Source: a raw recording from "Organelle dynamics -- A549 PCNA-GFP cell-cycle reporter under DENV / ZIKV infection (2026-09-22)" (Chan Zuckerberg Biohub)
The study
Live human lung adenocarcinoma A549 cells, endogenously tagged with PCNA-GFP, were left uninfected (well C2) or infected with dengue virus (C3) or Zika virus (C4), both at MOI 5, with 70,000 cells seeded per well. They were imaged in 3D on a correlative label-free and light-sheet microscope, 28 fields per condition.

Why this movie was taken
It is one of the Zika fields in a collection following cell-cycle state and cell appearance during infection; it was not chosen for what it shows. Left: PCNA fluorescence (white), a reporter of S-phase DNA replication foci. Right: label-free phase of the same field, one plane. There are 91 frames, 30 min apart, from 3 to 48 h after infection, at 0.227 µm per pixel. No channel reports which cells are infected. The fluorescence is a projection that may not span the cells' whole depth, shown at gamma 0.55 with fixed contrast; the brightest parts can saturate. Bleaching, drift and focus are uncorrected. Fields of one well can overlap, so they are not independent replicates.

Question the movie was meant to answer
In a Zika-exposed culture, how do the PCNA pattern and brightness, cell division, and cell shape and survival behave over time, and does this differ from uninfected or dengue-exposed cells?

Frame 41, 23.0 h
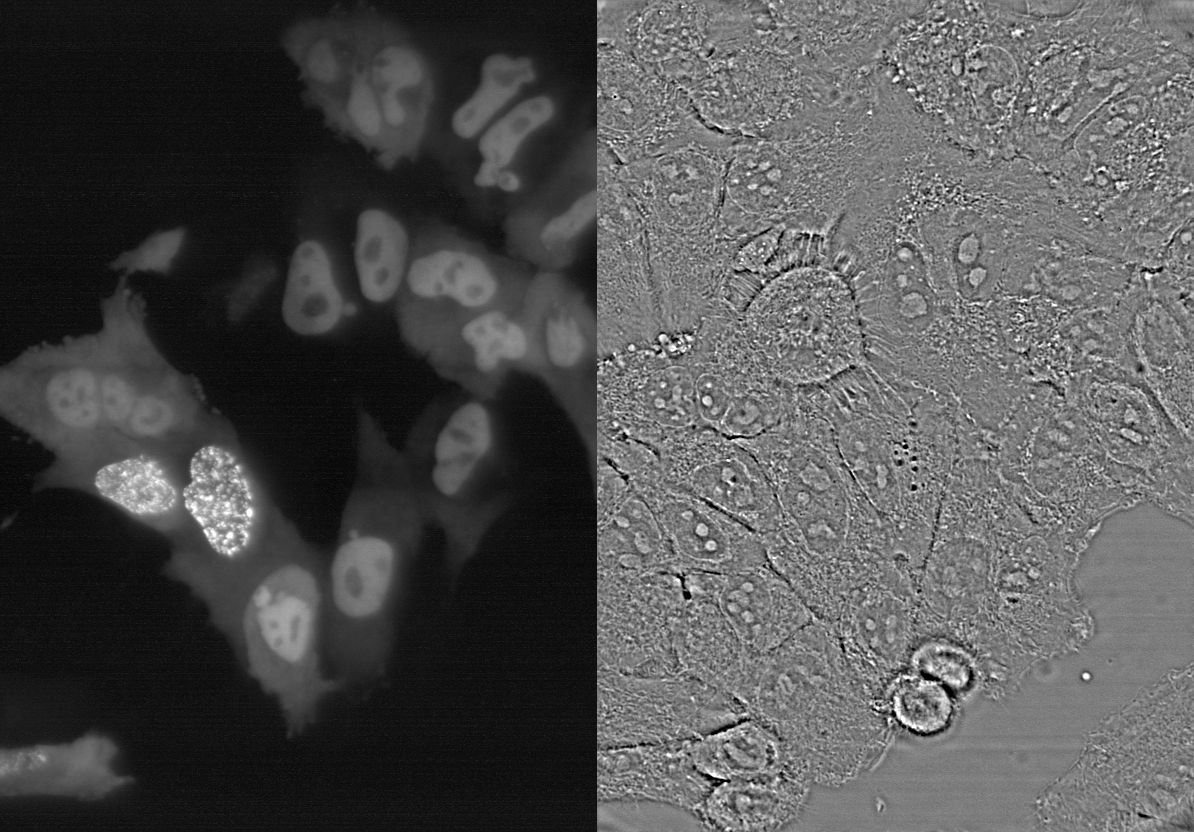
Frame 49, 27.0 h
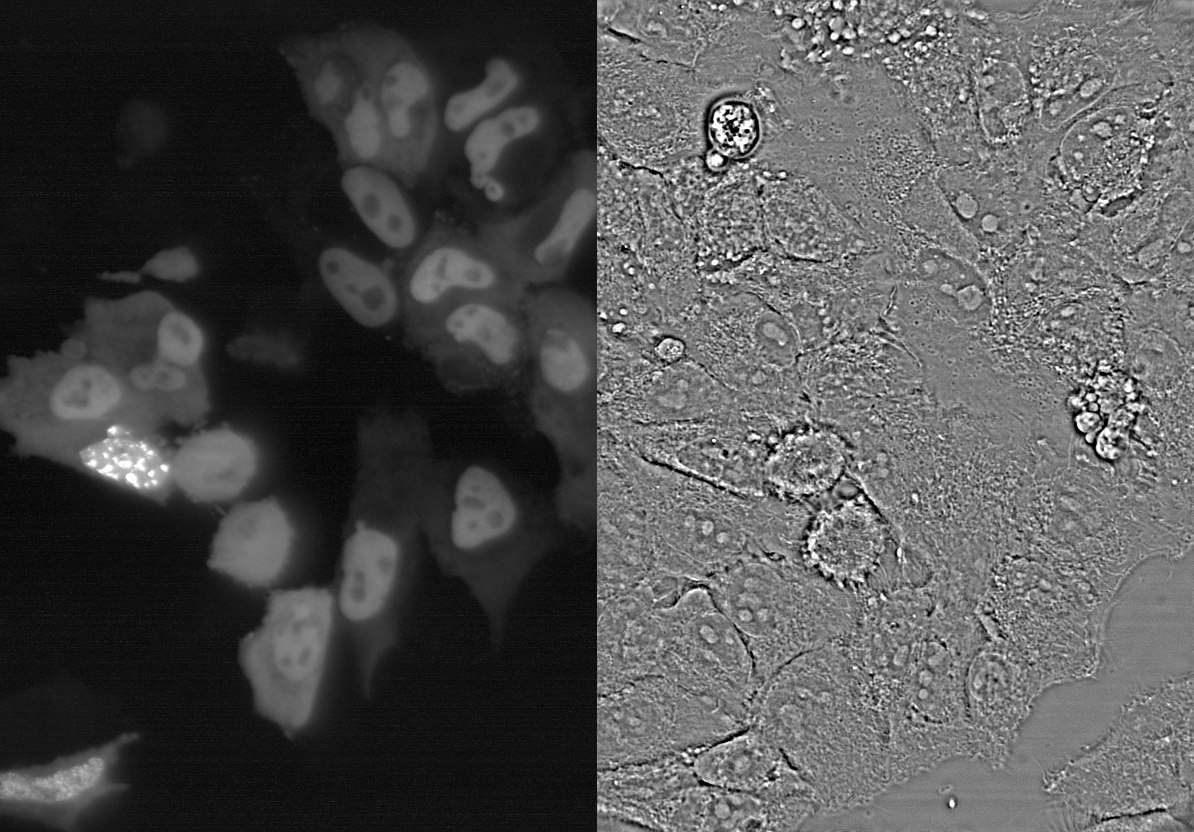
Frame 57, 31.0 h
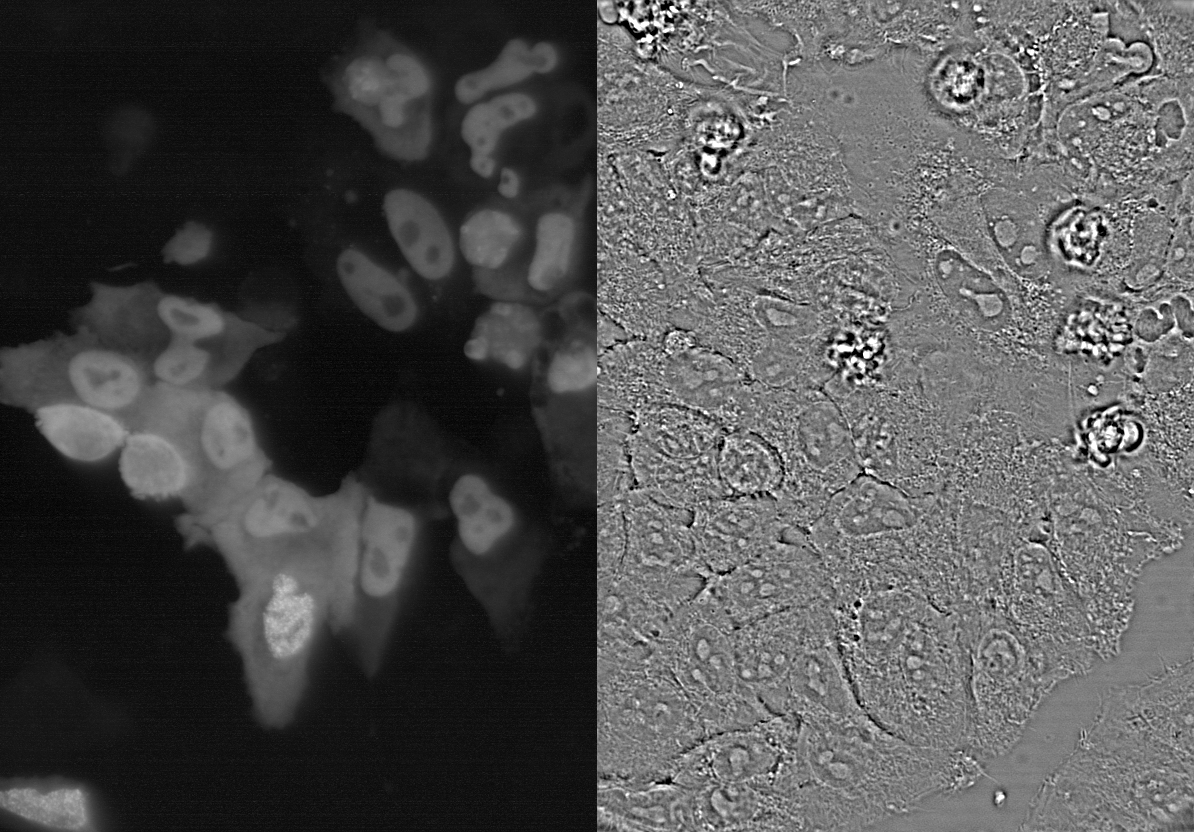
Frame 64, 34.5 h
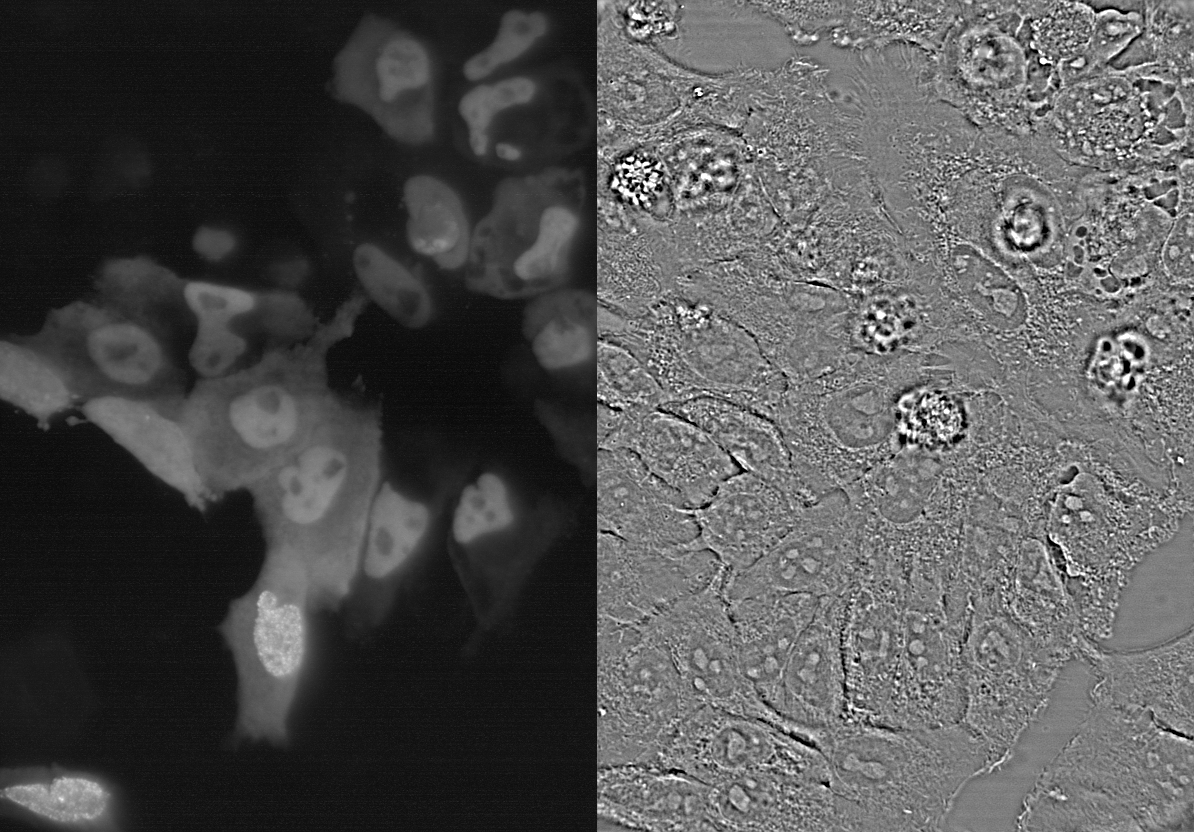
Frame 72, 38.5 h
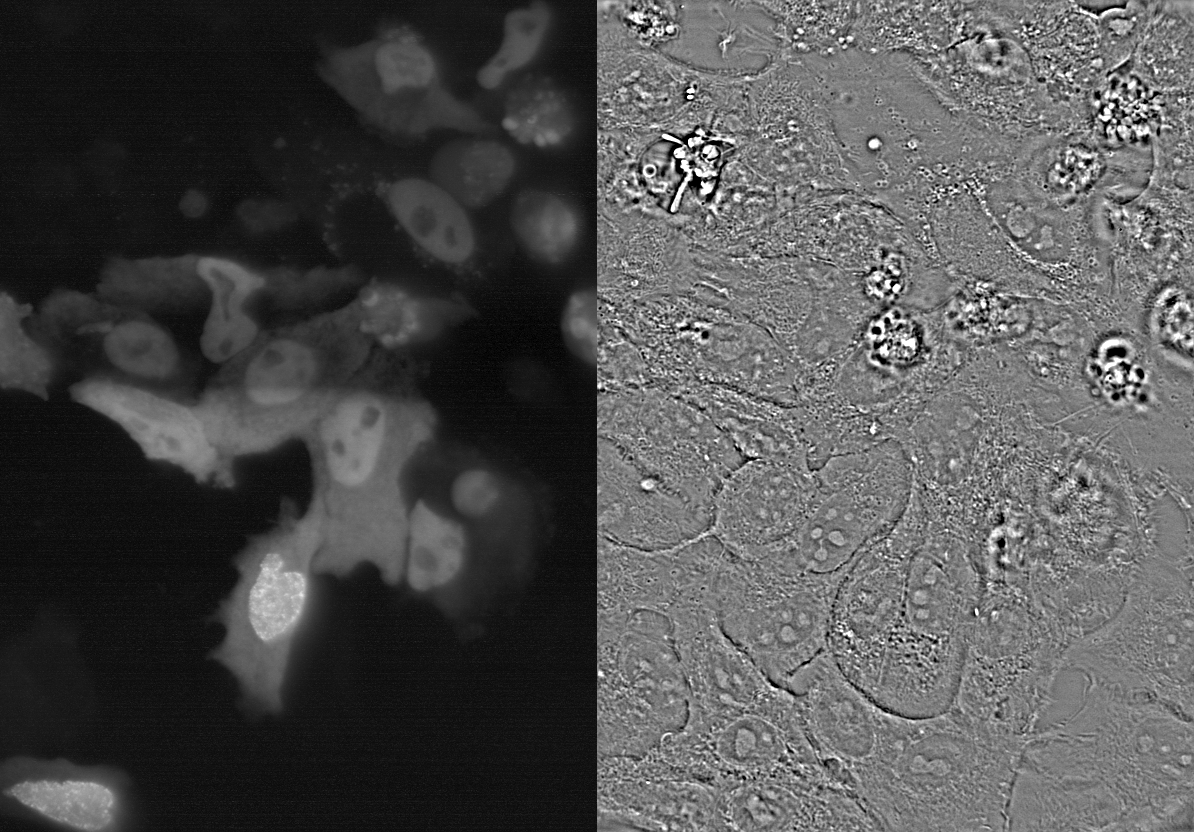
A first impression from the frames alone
S phases that begin late are much longer than those that begin early. Seen: three S phases begun by 13.5 h last about 13-15.5 h. The edge nucleus keeps foci for about 25 h, and the central nucleus still has them after 20 h. The central nucleus holds a dense pattern for many hours before it shows fewer, larger foci. Both cells also waited unusually long before S. Inference: forks may be slowed or origin firing reduced, for example by limited nucleotides, protein synthesis or replication stress. Alternatively, both cells may have entered S carrying damage from a long G1. PCNA can also stay on DNA during repair or at stalled forks.

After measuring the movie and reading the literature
Two late-starting S phases drag on under Zika
In one Zika-exposed field, the two cells that began copying their DNA late (22.5 and 28 h after infection) took 25.5 h and more than 20 h, against 12.5-15 h for three early starters and at most 18 h for 16 uninfected cells.

Tests that are missing come first: nothing marks infected cells, and DNA synthesis, fork speed and damage were not measured. A field-level test was not run, and three fields against three could not reach p below 0.1.

PCNA foci change in a fixed order through S phase, from patchy to dense to a few large spots, and then vanish. I tracked 41 S phases, 20 in three Zika fields and 21 in three uninfected fields, and read onset and end on image strips.

The first reader's timings hold. In the main movie three early S phases last 12.5, 14 and 15 h. The edge nucleus carries foci for 25.5 h, then loses them over its last frames. The central nucleus has foci for at least 20.5 h and begins to coarsen only near the end. Its sister, from one mitosis at about 5 h, entered S at 13.5 h and took 14 h.

All 16 complete uninfected S phases last 12.5-18 h, and the ten that began at 18 h or later last 12.5-17 h. Age of culture and light dose are therefore poor explanations.

Across the Zika fields the picture is weaker. Eight of ten S phases begun by 17 h finished within 15 h, but two were unfinished at 17.5-18 h. Of ten begun later, two exceed every uninfected S phase, both in the main movie; a third is unfinished at 17.5 h; one died at 17 h; one finished in an ordinary 16.5 h; two lost their foci after 8.5-9.5 h and died; three were followed too briefly. The late Zika v late uninfected comparison gives p=0.003 at cell level, with sisters included and a cut chosen afterwards. Without the main movie my hand calculation gives z about 2.4, resting on three cells of one field. In uninfected fields later S was slightly shorter (p=0.015), so field differences of a few hours exist.

A long G1 fits the two longest cases. Against it, one Zika cell with a G1 of about 5 h was unfinished at 17 h, and an uninfected cell that waited about 17.5 h took 12.5 h. Ordered substages argue against static repair foci. Weak focus contrast in slow nuclei overlaps the uninfected range and could partly be projection blur.

I favour slowed or stalled host replication as infection matures, at about 0.6; mechanism is open. The nearest paper opened reports S-phase accumulation and poor BrdU uptake for SARS-CoV-2. Left as new are single-cell durations under Zika; Hammack 2019, cited in a check, was not opened. Antigen staining, EdU, fibres and more wells are needed.

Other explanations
1. Culture age, crowding or light dose slows all late S. Against: 10 of 10 completed late mock S phases (onset 18.5-32 h) last 12.5-17 h. About 0.07. A well C4 or local field effect unrelated to virus is not excluded: about 0.13.
2. Damage carried from a long G1. For: A7 waited about 23 h, and A8 showed no S for 19.5 h; those are the two longest cases, so this fits the main movie well. Against: F1 waited about 5 h and was unfinished at 17 h; mock B6 waited about 17.5 h (lineage by tracker) and took 12.5 h. One cell each. About 0.12.
3. PCNA kept on DNA for repair or at dead forks. Against in A8 and A7: ordered substages. Possible in the cells that fade and die. About 0.08 for A7 and A8.
4. Chance, cell-to-cell variation, post-hoc cut. Two long cells of 10; sisters and fields not independent. About 0.12.
5. Dying cells arrest first: explains E1, E4, F1, F4, not A7 or A8, which stay alive to the end.
(Rivals can act together, so figures are not exclusive.)

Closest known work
Nearest opened: PMC10104783 (passages). SARS-CoV-2 lowers CHK1, RRM2 and dNTPs; infected cells accumulate in S with more BrdU-negative S cells, which the authors call prolonged S phase. Same kind of result for another RNA virus. Differs: population flow cytometry at 48 h, no single-cell durations or onset dependence.
PMC9093132 (passages): ZIKV in neural progenitors causes DNA damage, no Chk1/Chk2 activation, unscheduled mitosis. No S-phase timing in the passages returned.
PMC9606669 (passages): ZIKV and DNA-PKcs in A549 and RPE; no S-phase length in the passages returned. It cites Hammack 2019 (PMC6798117, ZIKV DNA damage response), NOT opened; from memory it reports S-phase perturbation and is the main prior-art risk.
PMC7366693 (passages): integrated stress response or cycloheximide slows forks through histone loss. Mechanism only; no virus experiment in the passages read.
PMC9235186 (abstract only): duck hepatitis A virus raises the S fraction. PMC10383090 (abstract only): HCV lowers ribonucleotide reductase.
Left as new: live single-cell S durations in a Zika-exposed culture, and a sister pair with 14 h v more than 20 h.

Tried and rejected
Automated blob tracking merged neighbours and edges; replaced by seeded tracking with visual strips. Trackers swapped sisters or jumped to debris in some stretches (E5, E8, F3/F1, F8, F12, C5, C7 duplicates); dropped, deduplicated, or, for F12, read by eye.
Could projection or excerpting produce it? A projection cannot make foci last for 25 h in two nuclei while neighbours go smooth on time; frames are 91 distinct images and gamma was inverted before measuring. It could lower focus contrast, hide faint foci, or mimic fading in rounding, dying cells (E1, E4, F1, F4), so those fades are not secure. The 48 h window truncates late S phases and cannot lengthen them. Field edges cut A8, A2 and E2. Defocus at f91 in A8 is unlikely: foci thin over f88-90 and nucleoli are visible. 'Late S is always long' rejected: mock goes the other way.
Withdrawn from my first draft: that most late Zika cells took far longer, and that both other fields repeat it.

